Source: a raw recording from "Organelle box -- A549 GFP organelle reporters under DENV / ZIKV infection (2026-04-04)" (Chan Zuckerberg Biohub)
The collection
Live A549 human lung adenocarcinoma cells, each well carrying one GFP-tagged organelle marker, were imaged in 3D every 6 h on a spinning-disk confocal under three conditions: uninfected, Dengue-infected and Zika-infected. For this marker there is one well per condition and nine fields per well. Fields of one well may overlap and are not independent replicates.

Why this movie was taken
It is one field of the uninfected control (well D4), a comparison for the infected wells. Left: GFP-tagged PEX3, a peroxisome marker, as the archive's maximum projection, which may not span the cells' whole depth. Right: label-free phase reconstructed from brightfield, one plane of the same field. Five frames at 0, 6, 12, 18 and 24 h after the first frame; filming began a few hours after virus was added to the infected wells. Scale 0.352 µm per pixel. Fluorescence is reduced in size and shown at fixed contrast with gamma 0.7, so the brightest parts can saturate. Bleaching, drift and focus were not corrected. Cells can move, divide or detach unseen between frames. Machine-predicted nucleus and membrane channels are not shown. The field was not chosen for what it shows and may be uneventful.

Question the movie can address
Without virus, what do the peroxisome signal and the cells' number, shape and arrangement look like over 24 h, and does anything change?

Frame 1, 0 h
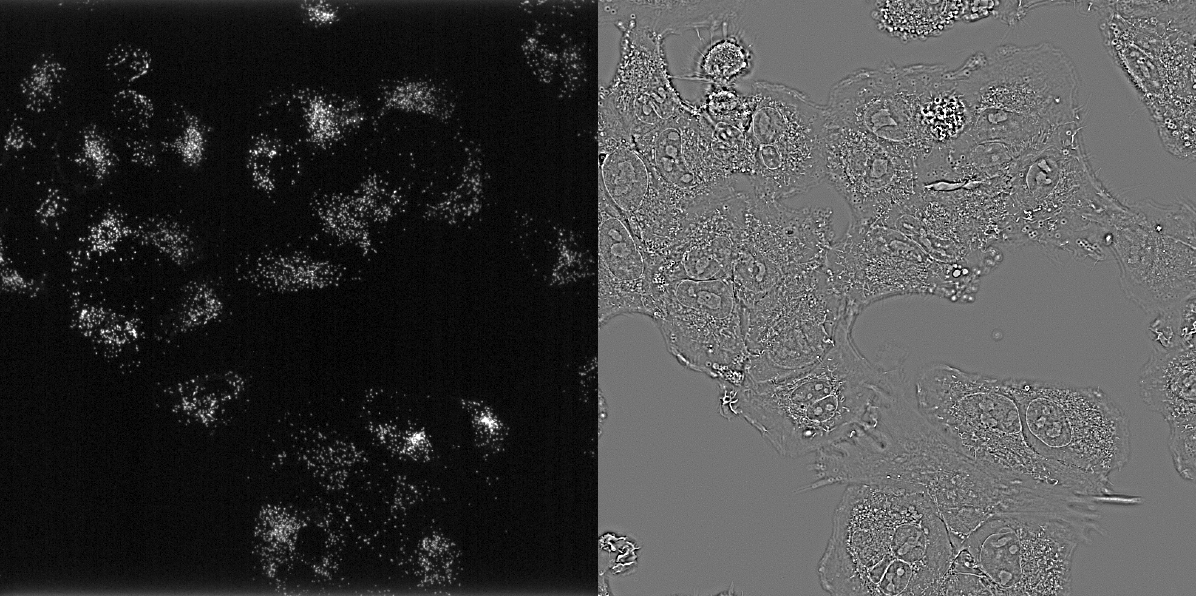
These A549 lung epithelial cells carry GFP on PEX3, a peroxisomal membrane protein that recruits PEX19 and its membrane-protein cargo, so each punctum should be a peroxisome or a small cluster of them. Peroxisomes oxidise very-long-chain fatty acids, help make ether lipids and handle hydrogen peroxide. They spread along microtubules, and their number reflects growth, fission and pexophagy. They also host MAVS for antiviral signalling, and other work has found peroxisome loss in flavivirus-infected cells [PMC8874546]. This uninfected field shows how the population behaves without virus.

The cells form spread, subconfluent islands with tight contacts, thin lamellae facing open substrate (about a third of the field) and clear nuclei with nucleoli, so most look healthy and have room to migrate and divide. Their peroxisomes are mainly discrete puncta that leave the nuclei dark. Some cells pack them densely beside the nucleus, probably near the microtubule-organising centre, while others scatter them widely; signal strength also varies, from differences in tagged PEX3, peroxisome number or cell thickness.

Two rounded cells touch at the edge of the upper-left island, with PEX3 signal along their margins, streaked in one. They could be newly divided, detaching or dying. A coarsely granular round body lies on or in the neighbouring sheet, and PEX3 puncta from the flat cell beside it overlap one half, so it could be a dying cell, debris or vesicles packed inside a flat cell. Another granular cell, cut by the upper edge, has a blebbed margin yet keeps a bright PEX3 cluster.

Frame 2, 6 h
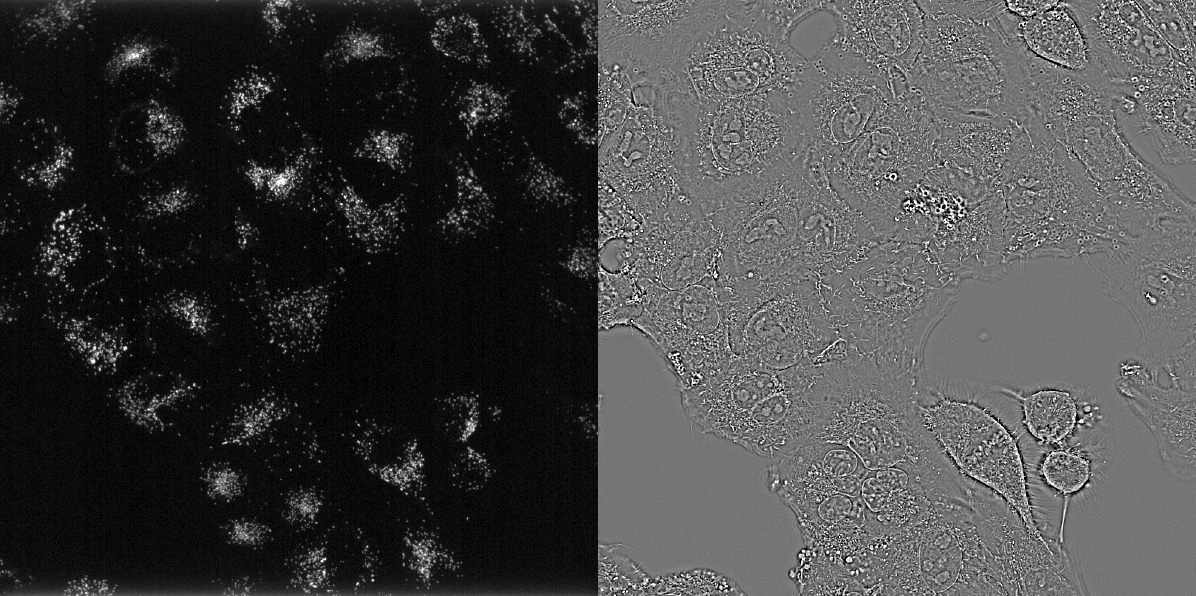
The uninfected sheet is growing and closing its gaps: open substrate falls from about a third to a fifth of the field, more cells fill its upper part, and lamellae join islands that were separate, probably by division plus spreading, though entry from outside could add cells.

Beside the remaining gap, where two flat cells sat at 0 h, one cell is now in mitosis. It has contracted to a spindle-like shape fringed with fine retraction fibres, has no visible nucleus, and carries a band of chromosome-like bodies across its middle, probably a metaphase plate. PEX3 puncta avoid the band, and their signal is about four to five times stronger on its tapered side, so peroxisomes are not evenly arranged about the plate at this moment. Next to it are two touching round cells of similar size. The simplest reading is that the other flat cell has divided and its daughters have yet to respread; each holds PEX3 puncta. The blebs beside them leave stress or detachment possible. The rounded pair at 0 h is gone and the area holds flat cells, which fits respreading, but they cannot be followed.

Elsewhere peroxisomes stay punctate and mostly juxtanuclear, with no population-wide loss. One cell at the left has larger, brighter puncta, perhaps clustered peroxisomes, and a few nuclei have a faint rim, possibly tagged PEX3 in the ER or nuclear envelope.

The granular body is now an irregular cluster with PEX3 puncta among part of it, which fits cell remains or vesicles within a flat cell.

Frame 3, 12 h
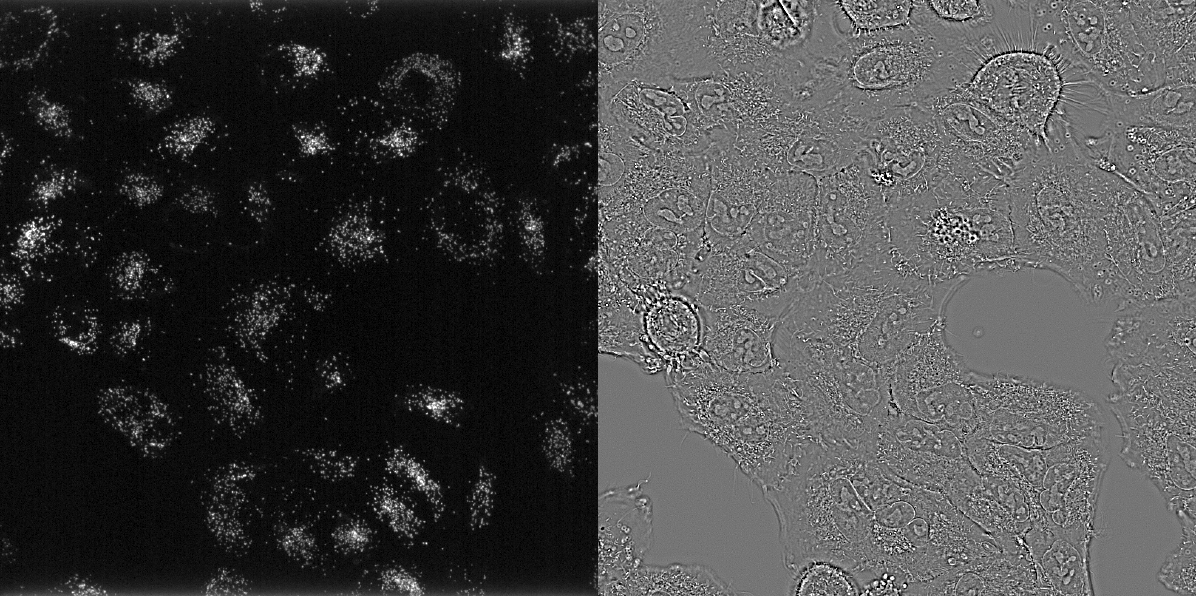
The uninfected sheet keeps growing and spreading, leaving about an eighth of the field open. The mitotic cell and the two round cells beside the gap are gone, and a continuous group of flat cells with clear nuclei and PEX3 clusters occupies their place. This favours completed division and daughters respreading over detachment, although six hours unseen prevents tracking. Open substrate has shrunk there.

Other cells have rounded. The large one at the upper right, ringed with retraction fibres, has no visible nucleus and a textured band across its middle that is probably aligned chromosomes, and its PEX3 puncta form a ring around a darker centre. That fits mitosis, with peroxisomes kept outside the spindle region. Unlike in the 6 h mitotic cell, they lie at similar density on both sides of the band. The cell rounded at the left sheet edge has a similar but lopsided PEX3 ring and a beaded margin, so division or stress are both possible. Further rounded cells are cut by the upper and lower edges.

Elsewhere peroxisomes remain discrete, mostly juxtanuclear puncta, and the cell with enlarged puncta is no longer distinguishable. The granular material is a compact cluster beside the nucleus of a flat cell, with PEX3 puncta filling the spaces between its vesicles. That makes vesicles inside this living cell, perhaps engulfed remains, more likely than debris lying on top, although a projection cannot prove depth.

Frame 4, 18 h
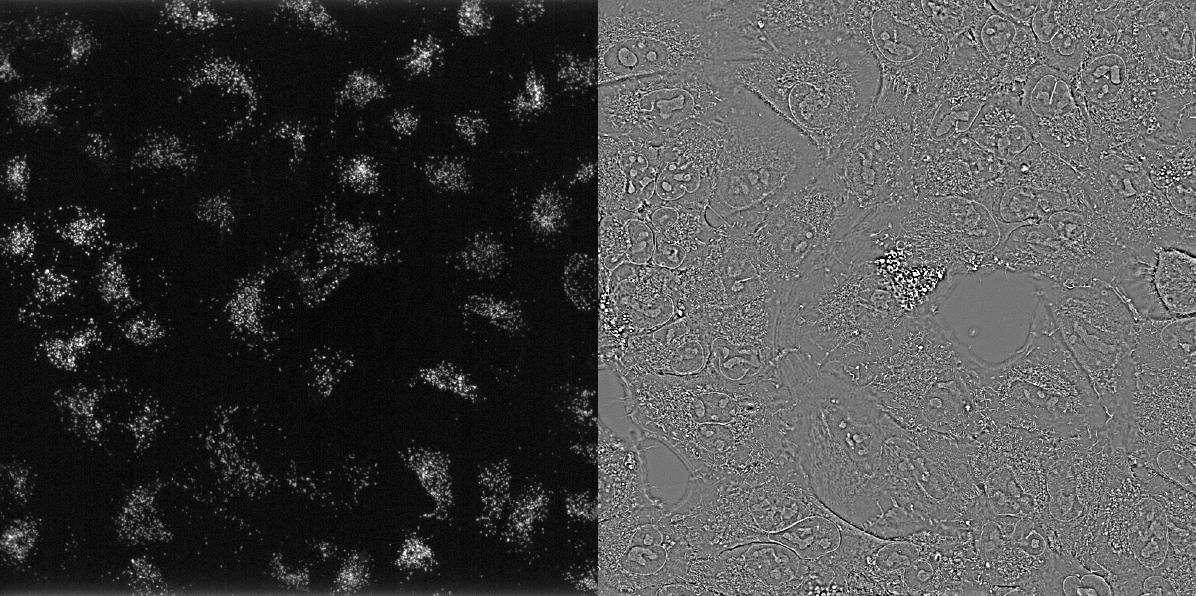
The uninfected sheet is approaching confluence. Cells have advanced into the large gap from several sides, reducing it to a rounded hole, and have filled most of the open substrate at the lower left and lower right, so only about 2% of the field is still open. Crawling lamellae probably drive this, with division adding cells. A very broad cell with fine parallel striations, perhaps stress fibres, now occupies part of the lower sheet.

Both cells rounded at 12 h are gone, and flat cells with clear nuclei and PEX3 puncta occupy their areas. This supports respreading after mitosis, though daughters cannot be identified and detachment remains possible. Another rounded cell lies at the right edge, so rounding continues.

Peroxisomes remain discrete and abundant. One large cell in the upper left holds them in a crescent beside its nucleus, suggesting polarised organelle positioning rather than peroxisome loss. The coarse granular material now borders the hole and covers about twice its 12 h area, with PEX3 puncta still among its vesicles. The same vesicle-filled cell may have moved and changed shape with the sheet, or another cell may be dying there.

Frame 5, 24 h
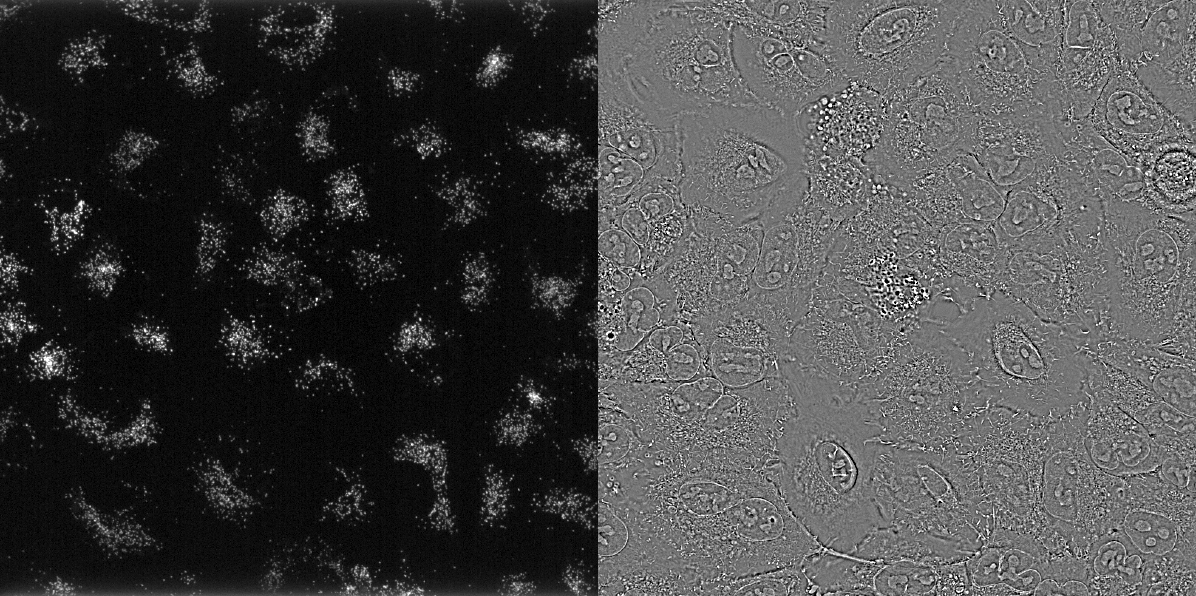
The uninfected sheet has become essentially confluent. Cells have closed the rounded hole, where a broad cell with a smooth lamella and its own PEX3 cluster now sits, and the lower-left gap is filled too. Crawling and spreading probably did most of this, since no division is clearly caught. A rounded cell remains near the right edge, but it lies in a different position from the 18 h one and cannot be matched to it; mitosis or stress would both fit.

Peroxisomes stay discrete and abundant, as compact juxtanuclear clusters, crescents or partial rings around nuclei. The close-up cells have rearranged, with no population-wide loss or aggregation, so cell-to-cell variation is part of this field's baseline.

The coarse granular cluster persists, and a second vesicle-filled mass has appeared on the upper sheet, with only sparse, dim PEX3 puncta. It is probably a dying or heavily vacuolated cell, or remains carried in, so local cell damage can occur without virus.

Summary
A549 cells build an epithelial sheet by spreading, crawling and dividing, while each cell keeps a population of peroxisomes, marked here by PEX3 puncta. Peroxisomes are generally moved along microtubules and maintained by growth, fission and pexophagy, none of which six-hour sampling resolves. At 0 h the cells formed islands with about a third of the field open. By 6 h they had joined across the upper field; beside the gap one contracted cell carried a chromosome-like plate, probably metaphase, next to a touching rounded pair that suggested a recent division. At 12 h flat cells occupied that place, and another large rounded cell with a chromosome-like band and a PEX3 ring suggested a further mitosis. By 18 h flat cells had replaced it and the main gap had shrunk to a rounded hole; by 24 h the sheet was essentially confluent. Peroxisomes stayed punctate, mostly beside nuclei, with varied compactness. Coarse granular material was present in every frame, and a second vesicle-filled mass appeared in the sheet by 24 h, suggesting limited local damage, vacuolation or cell death.

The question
The movie answers partly. Without virus, peroxisomes remain discrete and abundant in all five frames, often as juxtanuclear clusters, crescents or partial rings, with no evident population-wide loss or aggregation. Detected puncta rise by roughly a third to two-fifths as cells fill the field, but puncta per cell-covered area vary by less than a tenth around their mean. The cells do change: flat, nucleated cells become more numerous, and open substrate falls from about 31% to 20%, 12%, 2% and almost none. Three other fields of this well fill in the same way, although they are not independent replicates. Division contributes, with two likely metaphase cells caught. A mark on the substrate shifted by under 10 µm over the first 18 h, so stage drift cannot explain the closing, but cells may also have crawled in from outside. Peroxisome number per cell, turnover and small intensity changes remain unresolved because cells cannot be tracked, projection depth may be incomplete and bleaching is uncorrected. One field cannot establish typical variability, and any comparison with infected wells must account for rising density.

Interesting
First, the two likely metaphase cells differ in where they hold peroxisomes. At 12 h PEX3 puncta ring the spindle region at similar density on both sides of the plate; at 6 h the signal is about four to five times stronger on one side. In HEK293 and HeLa cells peroxisomes gather around both spindle poles, which was proposed to share them equally [PMC2633614]. The lopsided cell might even out before division or give unequal shares. I am fairly confident of mitosis, but not of the inheritance. Imaging every few minutes with DNA and tubulin labels, counting puncta in both daughters, would test it.

Second, neighbouring cells arrange peroxisomes differently, including one-sided crescents at 18 and 24 h. This could reflect cell polarity, microtubule organisation or crowding. The variation is clear, its cause unknown. Centrosome and microtubule labels, brief nocodazole treatment and different plating densities would separate these.

Third, granular material stays on or in the sheet from 0 to 24 h, although its continuous identity is uncertain. From 6 h PEX3 puncta lie among its vesicles, which points to a living, vesicle-filled cell, perhaps one that engulfed a dead neighbour, more than to loose debris; several cells may also have died or vacuolated. Confidence is low. Frequent 3D imaging with a membrane label, a death dye and a lysosome marker would distinguish engulfment from surface debris and vacuolation.

